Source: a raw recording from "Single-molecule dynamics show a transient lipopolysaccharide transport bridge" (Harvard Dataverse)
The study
The authors film single dye-labelled subunits (LptA, B, C, D or E) of the machine that carries lipopolysaccharide (LPS) from the inner to the outer membrane of bacteria, inferred to be live Escherichia coli. Fast movies (0.1 s per frame) serve tracking and slower ones serve spot lifetimes; other sets vary LptC forms by arabinose induction or inhibit LpxC.

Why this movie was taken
It is one of many recordings of each subunit in untreated cells. Yellow to white is labelled LptC, the inner-membrane-anchored subunit (tag and dye unknown; 'LT16' in the file name is unexplained). Blue is cell bodies from one inverted phase-contrast still taken about 22 s earlier and repeated in every frame, so it cannot show change and may be offset. TIRF lights only the cell side next to the coverslip. Single panel, no stimulus: 150 frames, 0.10 s apart, 0 to 15.2 s of a 51 s recording; 30.7 µm crop chosen for many spots, 0.080 µm per pixel. Lightly smoothed, static background subtracted, fixed contrast (brightest objects saturate), no bleach or drift correction. Spots can vanish by bleaching, blinking or leaving the lit zone; some may be dye on the glass.

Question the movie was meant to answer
How do individual LptC spots behave over time in untreated cells, and where do they lie relative to the cell bodies?

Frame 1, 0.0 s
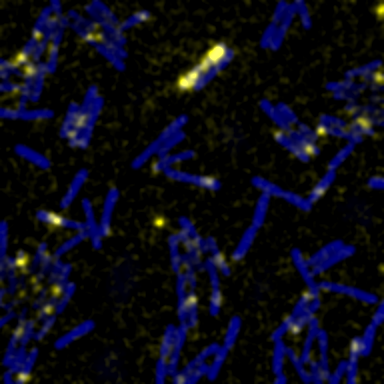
In these presumed E. coli cells, LPS is made at the inner membrane and has to cross the periplasm to the outer surface. In other work, ATP hydrolysis by LptB powers LptFG to extract LPS, which passes to LptC, held in the inner membrane by a single helix, then along periplasmic LptA to LptD/E in the outer membrane. LptC is therefore a joint in the bridge. A copy docked into a complete bridge should be nearly stationary, because outer-membrane proteins barely diffuse, whereas an unbridged copy should wander in the inner membrane within tenths of a second. This recording tests which behaviour single LptC molecules show, and for how long.

At the start, labelled LptC is sparse. Many cells show no spot, and others carry one or a few discrete spots at mid-body or near a pole, with no single favoured site. The blank cells probably hold unlabelled, bleached or out-of-reach LptC rather than none. One cell is loaded along its whole length, brightest toward both ends, perhaps from heavy labelling or a damaged envelope taking up dye; its signal sits beside its outline, so the cell may have shifted since the still. A compact spot well away from any cell is probably dye on glass. One frame cannot separate docked from mobile LptC.

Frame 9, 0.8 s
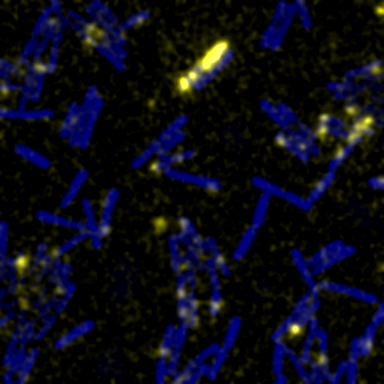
LptC already shows both behaviours expected of it: some molecules hold still while others wander or disappear. In the lower-right cell group one spot keeps its place and tightens over 0.8 s, and one in the crowded lower-left group also stays. In other work, a single-helix inner-membrane protein diffuses at about 0.2 µm²/s [PMC4276291], enough to travel roughly 0.8 µm in this time, so these copies are probably tethered, perhaps docked in bridges, though stuck dye would look similar.

Elsewhere, in the close-packed cells at centre right, a compact spot blurs at 0.3 s, is lost at 0.4 s, and compact signal returns by 0.5 s nearby, as expected if LptC moves during an exposure; exchange between two molecules is also possible. The outer arm of the V-shaped cluster loses its bright spot by about 0.5 s, through bleaching or movement out of reach.

In the heavily loaded cell, signal spreads from one pole toward mid-cell, so part of its label is mobile. Away from cells, one spot lasts a single frame and the older one dims and broadens, fitting loosely held dye or protein.

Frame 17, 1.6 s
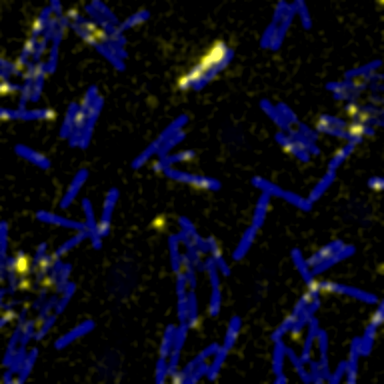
LptC keeps exchanging between held and mobile states, and one copy thought to be tethered now lets go or is replaced. In the lower-right group, the steady spot stays bright to 1.2 s, then weakens over about half a second while shifting some 0.5 µm along the cell; that fits release into slow movement, or a second, dimmer molecule nearby, better than a single bleaching step. The spot in the crowded lower-left group holds its place and brightens by 1.5 s, probably because another molecule overlaps it.

In the central cell group, LptC moves from near a pole about 0.8 µm inward by 1.2 s, then lingers there, as expected for an unbridged copy roaming the inner membrane, if this is one molecule. New spots appear by 1.3 to 1.5 s along the upper-left cells and at a pole below them. Bleaching cannot create spots, so LptC probably diffused into the lit side or slowed, or the dye unblinked.

The off-cell spot tightens again in place, so it looks anchored rather than loosely held, and fading alone does not prove movement.

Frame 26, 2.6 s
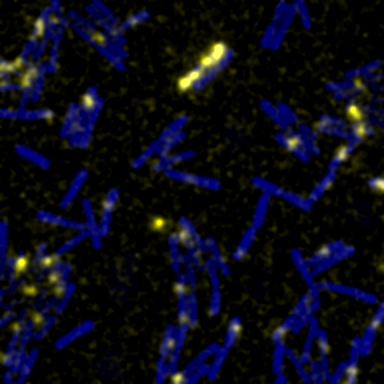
LptC now shows an intermediate behaviour: it roams within a small patch rather than being locked or crossing the cell. In the close-packed cells at centre right, one signal shifts only about half a micrometre inward over a second, briefly splitting in two at 2.2 s. That fits slow or interrupted diffusion, or two overlapping molecules. Joining LptB2FG, with which LptC forms a stable complex in other work [PMC6744409], would slow it but not pin it; capture by an anchored LptA chain could. In the kinked chain beside them, LptC stays within a few tenths of a micrometre and gains signal, a better candidate for docking.

In one cell of the V-shaped cluster, LptC near the base fades while a second spot appears about 2 µm further out; both are visible at 1.8 s, so these are two molecules rather than one jump. The new one then lingers.

The lower-left held spot changes from elongated to round, supporting the earlier overlap idea. The heavily loaded cell's signal breaks into clumps and strengthens at its dimmer pole, so some label still redistributes.

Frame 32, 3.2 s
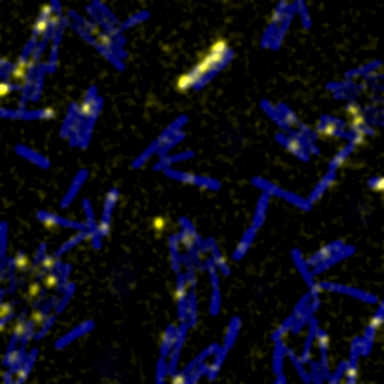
LptC seems to alternate between roaming and pausing, and the better docking candidate from the last note now looks weaker. In the kinked chain, its spot fades and creeps about 0.6 µm along the cell toward the kink by 3.2 s. A bridge anchored through the outer membrane should not move that far, so this was probably a slow or briefly captured copy, unless a second molecule took over.

In the short cell beside the close-packed group, LptC gathers at one end at 2.9 s, blurs, and tightens about 1 µm inward by 3.2 s, as expected if a mobile copy stopped. In the neighbouring group, the spot smears by 2.7 to 2.8 s and re-forms nearby at 3.0 s, consistent with release and recapture or with exchange.

One arm of the V-shaped cluster now carries two spots, supporting the suggestion that different molecules explained its earlier jump. Several spots in the crowded lower-left group keep their places, remaining the stronger candidates for tethered LptC.

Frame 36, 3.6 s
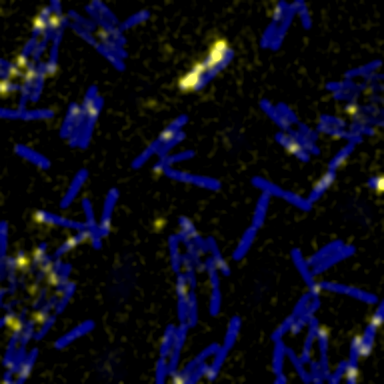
LptC keeps roaming between short pauses, and some holds now prove too brief for a lasting bridge. In the short cell beside the close-packed group, the spot that had seemed to stop instead drifts about 0.6 µm further inward while staying bright to 3.5 s, then fades abruptly at 3.6 s. It was therefore moving slowly rather than docked, and bleaching or a faster run could have ended it.

In the V-shaped cluster, one arm's LptC smears and then tightens at the outer pole, about 0.9 µm away, within 0.4 s. This looks like free inner-membrane diffusion, the pole confining its path. In the neighbouring arm, a faint streak at 3.5 s becomes a compact spot at 3.6 s, suggesting slowing.

By contrast, two spots in the crowded lower-left group stay put, and a new one in the central fork of cells holds from 3.3 s; these remain plausible docked copies. The off-cell spot drops in brightness without moving at 3.5 s, showing that dye loss or blinking alone can mimic release.

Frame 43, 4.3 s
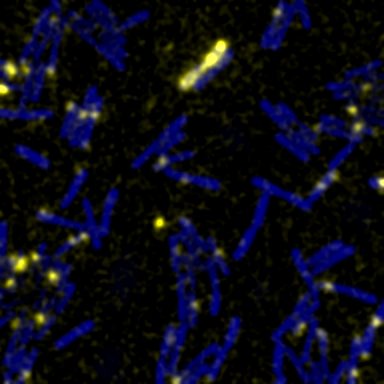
LptC turns over at several apparent holding sites, while a few copies persist as better candidates for bridges. The spot in the central fork, which I called plausibly docked, collapses by 3.7 s after only about 0.4 s, so it no longer supports docking; bleaching or a brief capture could explain it. In the close-packed cells, LptC shifts slightly, blurs and is lost by 4.1 s.

In the V-shaped cluster, the polar spot fades in place. The neighbouring arm holds two LptC spots about 1 µm apart, faint together at 4.0 s, and the one nearer the junction then becomes the brighter, so this is a change of relative brightness between two molecules rather than one molecule travelling. In the lower-right fork, signal stretches from the cell junction into the adjoining cell. LptC cannot cross between separated cells, so this is either a shift within one cell or two molecules.

Two spots in the crowded lower-left group and one in the right-edge group hold position throughout, consistent with tethering. The off-cell spot dims at 3.9 s and recovers in place, again showing dye flicker without release.

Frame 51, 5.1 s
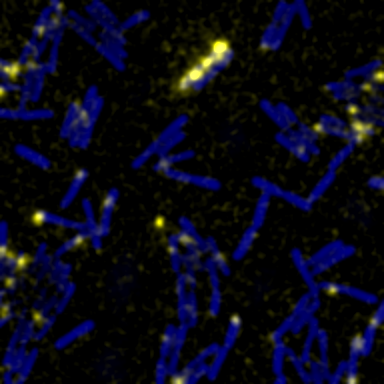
LptC is seen to slow and stop in one cell, while some longer-held copies drop out. In the lower-right fork, the signal that stretched from the junction slides outward and by about 4.6 s settles roughly 2 µm from it, where it stays: a mobile copy probably became held, unless a second molecule took over.

In the V-shaped cluster, faint polar signal tightens and brightens from 4.8 s, so the earlier fading there need not have meant permanent loss: LptC may have slowed at the cap, the dye may have recovered, or another molecule arrived. The lone cell above keeps LptC near the pole facing away from the cluster from about 4.5 to 5.1 s. A pole is where a diffusing molecule's path turns back, so these holds do not by themselves show docking.

In the crowded lower-left group, one recently formed bright spot is gone by 4.6 s, and the brightest drops but leaves a weaker spot, as expected if one of several overlapping dyes bleached or left. The small right-edge cell loses its spot between 5.0 and 5.1 s, equally consistent with bleaching. One spot within the neighbouring right-edge group still keeps its position, remaining a plausible bridge-bound copy.

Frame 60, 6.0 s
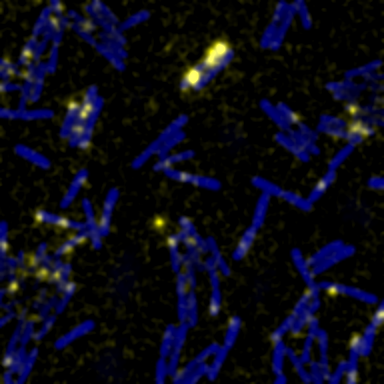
LptC in the lower-right fork now looks tethered: about 2 µm along the cell from the junction, the spot that slid there keeps its place from 5.1 to 6.0 s and is tight at the end, well beyond the time a free membrane protein should need to leave. A bridge could hold it, as could stuck dye. One spot in the right-edge group also persists.

Elsewhere LptC pauses only briefly. In the tight cluster of parallel cells at left, a compact spot forms by 5.3 s, holds to 5.7 s, then broadens and resolves into two as others appear, probably mobile copies slowing or overlapping. The V-shaped cluster's polar spot is almost gone at 5.4 s and returns weaker by 5.7 s, with a second spot about 2 µm along the arm by 6.0 s. The lone cell's polar hold also fades by 5.5 s, so these poles look like transient stops.

The heavily loaded cell's signal regroups into two clumps, so its label remains mobile. The off-cell spot dims at 5.7 s and recovers in place.

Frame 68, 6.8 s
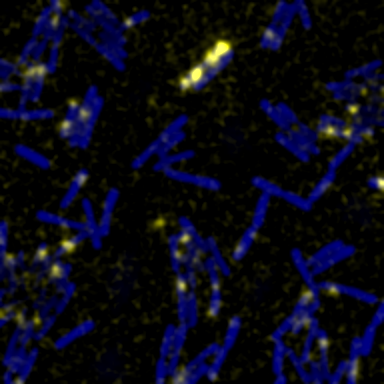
LptC clears from one cell's stopping places while a few copies remain held. In the V-shaped cluster, the arm carrying two spots keeps both to 6.1 s, and both fade by 6.4 s, so neither was a lasting dock; release into fast diffusion or loss of dye signal would look alike. In the neighbouring arm, faint LptC signal gathers into a streak by 6.5 s and tightens into one spot at 6.8 s, as if a mobile copy slowed.

The lone cell again shows LptC from 6.1 to 6.7 s, still toward the same end but about 0.4 µm further from the pole than before. A copy held at a different place in the same polar region fits confinement better than one fixed capture site. The small right-edge cell, blank since about 5.1 s, gains a bright spot from 6.7 s, so a copy probably entered the lit side or its dye recovered.

LptC in the lower-right fork flickers but has now kept its place for about 2.2 s, and one right-edge-group spot also stays, strengthening tethering. Two crowded lower-left spots persist from 6.4 s, too briefly to judge.

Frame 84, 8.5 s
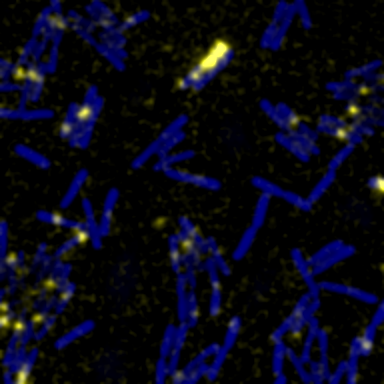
LptC now gives a clear example of slow travel along one cell, while one docking candidate strengthens and others end. In the V-shaped cluster, the spot in the arm nearest the crowded group holds at 6.9 to 7.1 s, glides about 1 µm toward the junction by 7.5 s, nearly vanishes at 7.8 s and brightens nearest the junction by 8.4 s. A briefly captured copy that diffused and slowed again would do this, though exchange could too. In the adjacent arm, spots near the junction and about 2 µm outward are both visible at 7.4 to 7.5 s, so two molecules are present.

The lone cell's LptC is lost after 8.0 s. Before that it touches the pole at 7.3 s, blurs about 0.9 µm inward by 7.5 s and returns part-way, so it roams a short polar region rather than staying captured.

One right-edge-group spot holds position throughout, the best bridge candidate here. The spot in the lower-right fork is gone by 8.0 s after about 3.3 s in place, by bleaching, blinking or release. The heavily loaded cell's signal concentrates toward one half as the other dims, consistent with mobile label or local bleaching.

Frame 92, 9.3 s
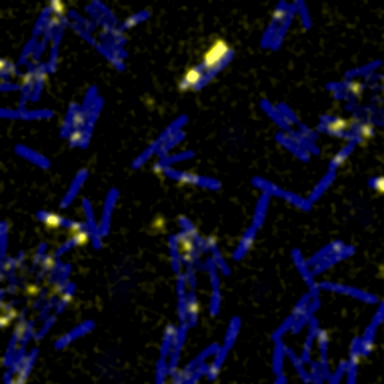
LptC loses its longest-held candidate. The spot at the margin of the right-edge group, in place since the start, dims at 8.8 s and is gone by 8.9 s. An almost 9 s stay of steady brightness ending within two frames looks more like one dye bleaching than a bridge coming apart, so the loss does not weaken the case for a hold. The spot lies between cell outlines, however, so dye on the glass is hard to exclude. In the short cell next to it, LptC shifts about 0.7 µm by 8.8 s, then stays to 9.3 s, fitting release and recapture, or exchange between molecules. The small right-edge cell keeps its spot.

In the V-shaped cluster, LptC in the outer arm blurs into a streak at 9.0 s, then tightens brightly slightly nearer the pole, as if mobile copies slowed and overlapped. The spot near the junction almost vanishes at 9.0 s and returns in place by 9.2 s, favouring blinking over release. A central spot in the crowded lower-left group holds to 9.0 s, then drops out abruptly.

The heavily loaded cell regains a compact clump in its dimmer half, so redistribution now explains its changes better than local bleaching alone.

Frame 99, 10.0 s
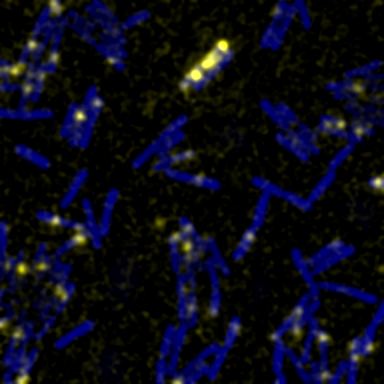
LptC copies now settle at fixed sites for about half a second or more, and some of their changes look like dye loss rather than release. In the lower branch of the kinked chain a spot appears by 9.2 s and is settled from about 9.5 s, and another holds at a pole in the upper-left group from 9.4 s. In the V-shaped cluster's outer arm, the spot tightens, then drops sharply at 9.6 s but stays in place to 10.0 s. That supports my overlap idea: one of at least two dyes probably bleached or left while another copy remained held. The spot near the junction also stays, brightest at 9.9 s and much weaker at 10.0 s, so brightness there changes without clear movement.

In the crowded lower-left group, two spots firm up by 9.6 s and keep nearly the same positions, though one fades at 10.0 s; these are too brief to call bridges. The small right-edge cell keeps its LptC but weaker, still a tethering candidate.

Mobile copies persist: the heavily loaded cell's large clump splits from 9.8 s into a tight polar spot and signal spread toward mid-cell, so its label is still redistributing.

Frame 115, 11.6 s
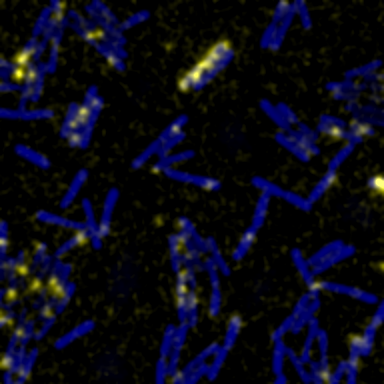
LptC yields a stronger tethering candidate: in the lower branch of the kinked chain, one spot has kept its place since about 9.5 s, scattering by only some 0.05 µm, where a free inner-membrane molecule should have roamed. A bridge could hold it, as could stuck dye. New spots also settle near a pole in the central fork and in the upper arm of the chain from about 10.7 s. The V-shaped cluster's spot near the junction stays despite dimming at 10.8 s, while the outer arm's spot is lost.

In the close-packed cells, LptC holds within about 0.4 µm from 10.3 to 11.1 s, then is gone by 11.3 s, fitting transient capture or bleaching. In the short cell beside them it smears at 10.3 s and settles from 10.8 s, as if a mobile copy paused.

The small right-edge cell's spot brightens strongly in place by 11.6 s, so another copy probably joined or a dye recovered.

The heavily loaded cell's clumps weaken into dimmer signal along its whole length. Redistribution within the lit side would not lower the total, so bleaching, or label moving out of the lit zone, probably contributes.

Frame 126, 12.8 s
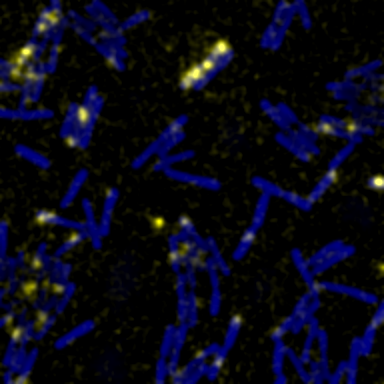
LptC in the lower branch of the kinked chain looks more firmly tethered: its spot has kept its place since about 9.5 s, and a second, higher in the chain, also stays put here. Bridges could hold both, but duration alone cannot exclude stuck dye. The small right-edge cell keeps its bright signal, probably from several copies.

LptC is still mobile elsewhere. In the parallel cells at left, scattered signal blurs at 11.8 s, then concentrates: from about 12.2 s one spot stays at a pole and another at mid-cell, which dims at 12.5 s and brightens in place. Mobile copies probably paused there. In the V-shaped cluster, the outer pole gains LptC at 12.0 s, nearly loses it, then regains it by 12.5 s, fitting repeated polar visits or blinking.

An off-cell spot brightens sharply in place, so a sudden gain need not mean arrival.

The heavily loaded cell regains bright clumps, but its total stays about a third or more below the starting level. Redistribution makes the clumps, and it does not rule out bleaching or movement out of the lit zone as the cause of the loss.

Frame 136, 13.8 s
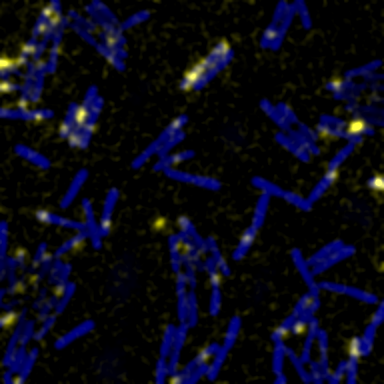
LptC in the kinked chain gives one of this movie's clearest cases for tethering: the lower-branch spot has now kept its place for more than 4 s, and the upper one holds through brief dimming. A free inner-membrane copy would probably have explored much of its cell by then. Docking in a bridge is plausible, but stuck dye is not excluded, because the off-cell spot stays just as still. The small right-edge cell also keeps its spot.

Beside the close-packed group, LptC at one end of the short cell almost vanishes by 12.9 s, is diffuse at 13.1 s, then concentrates strongly from 13.2 s, too bright for simple return of the earlier signal; several copies probably overlap there. In the close-packed cells, a pole gains LptC at 13.0 s and the neighbouring pole holds some from 13.3 to 13.6 s before losing it, fitting brief polar visits by different molecules.

The heavily loaded cell's bright polar clump persists to 13.1 s, then weakens while signal smooths into a streak over the opposite half. Its total is now little more than half the starting value, so mobile label is not the whole story.

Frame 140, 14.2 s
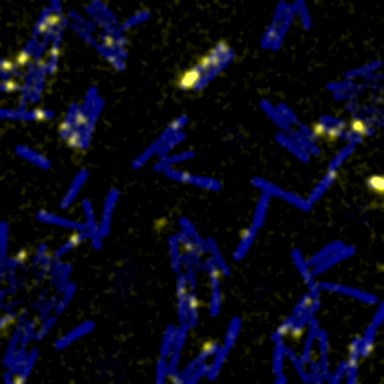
LptC in the short cell beside the close-packed group now looks like several mobile copies: the bright spot at one end weakens in place while the opposite end gains diffuse signal at 14.0 s that sharpens into two spots by 14.2 s. Some copies probably released and slowed about 2 to 3 µm away, though dye loss at one end and separate arrivals at the other would look alike.

My clearest tethering case flickers: in the kinked chain's lower branch, LptC fades almost completely at 14.0 s and is back within about 0.3 µm of its old place at 14.1 to 14.2 s. A return that quick and close fits blinking of a held copy, though brief release or a second molecule is possible. The upper spot keeps its place. The small right-edge cell's signal brightens and spreads inward along the cell, so several copies are probably present rather than one.

The heavily loaded cell's label breaks into clumps, then concentrates at one pole within about 0.2 s, too sudden a local gain for bleaching.

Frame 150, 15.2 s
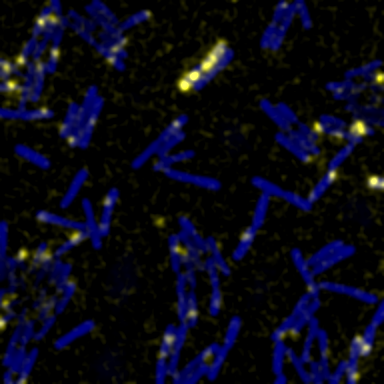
LptC in the upper arm of the kinked chain has kept its place since about 12 s and is still tight at 15.2 s; a spot at a pole in the upper-left group has held even longer, since 9.4 s. These are the strongest remaining tethering candidates. Bridges could hold them, though stuck dye could too. In the lower branch of the chain LptC almost vanishes around 14.6 s and returns at nearly the same place, favouring blinking or recapture at one site.

In the short cell beside the close-packed group, one end keeps strong signal while the opposite pair blurs by 14.7 s and leaves one compact spot by 15.2 s, fitting mobile copies. The parallel cells at left lose most of their spots by 14.9 s, through release or bleaching.

The small right-edge cell dims from 14.5 s and its signal resolves into two parts, so several nearby copies are likely. In the heavily loaded cell, the polar clump persists to 14.7 s, then label spreads along the whole length while the opposite half gains signal. Its measured total also rises by about a third near 14.6 s, which bleaching cannot do; label probably moved back into the lit zone, although saturation hides part of the signal.

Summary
LptC is the inner-membrane joint of the LPS bridge. In other work, LptB2FG uses ATP to pass LPS through LptC to LptA and on to LptD/E. A bridged copy should stay still; an unbridged one should roam the inner membrane, at about 0.2 µm²/s for a single-helix model protein [PMC4276291].

Labelled LptC was sparse and mixed in behaviour from the start. By 0.8 s some spots held while others blurred or vanished. Many holds were brief: the central-fork spot lasted about 0.4 s from 3.3 s. In the V-shaped cluster, one spot paused, glided about 1 µm by 7.5 s, dimmed, and brightened nearer the junction by 8.4 s. The longest holds were a spot at the margin of the right-edge group (0 to 8.8 s, between cell outlines), one in the crowded lower-left group (0 to 5.7 s), a pole in the upper-left group (9.4 to 15.2 s), the kinked chain (lower branch about 9.5 to 13.9 s, upper arm about 12 to 15.2 s) and the lower-right fork (4.6 to 7.9 s). Several other apparent docks moved, dimmed or split. The number of spots stayed nearly constant, as new ones kept appearing.

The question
The movie answers partly. Individual LptC spots range from sub-second wandering to holds of several seconds, and some seem to change state. Most spots, about four in five, lie on cell outlines, which cover under a quarter of the field; they occur at poles, mid-body and near junctions without one favoured site. The still cell image limits this, most visibly for the offset heavily loaded cell.

The kinked chain, the fork and the upper-left pole best support tethering, since they lie within cells. Docking in a bridge is an inference: the best-held spots scatter by 0.04 to 0.05 µm, no more than the off-cell spot, so stuck dye looks the same. Nor does confinement require a bridge to be complete; TonB is confined to about 0.27 µm in the inner membrane even without its ligand [PMC5147803]. Two molecules often mimic one that moves, and the off-cell spot flickers in place, so disappearance does not prove release. Bound lifetimes and mobile fractions need tracking and bleaching controls.

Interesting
1. LptC label is a mosaic that stops at cell boundaries. Over the whole movie, spots visit much of a labelled cell but never the adjoining stretch of the same outline: the kinked chain's lower branch, one long cell of the central fork and the lower-right fork's outer cell each have one visited part and one with no spots. In the chain and the central fork the boundary falls at a dip in the cell image, probably a septum, so sister cells seem to differ in labelling. The lone cell's repeated polar LptC (4.5 to 8.0 s) probably reflects the same confinement rather than polar capture. Several other cells stay dark or flash once. Confidence: high for the pattern, moderate for septa, low for why labelling differs. Test: stain membranes, and measure LptC and dye uptake per cell.

2. One cell carries far more label, which redistributes throughout. Its total falls to little more than half by about 13 s, then partly recovers, so label probably also leaves and re-enters the lit zone besides bleaching. Similarly bright cells occur in another untreated LptC recording and in an LptB one, which favours dye uptake by damaged cells over overproduction of LptC. Confidence: high for redistribution, low for cause. Test: viability stain, dye-only and untagged controls.

3. LptC may be caught in the act of being held. In the lower-right fork, signal near the junction slides outward from about 4.0 s, stops by 4.6 s roughly 2 µm from it, stays fixed for 3.3 s and then vanishes. This could be a mobile copy joining a bridge, or two molecules in succession, since two spots show at 4.1 s. Confidence: low to moderate. Test: two-colour imaging of LptC with LptD, asking whether stops coincide with LptD.

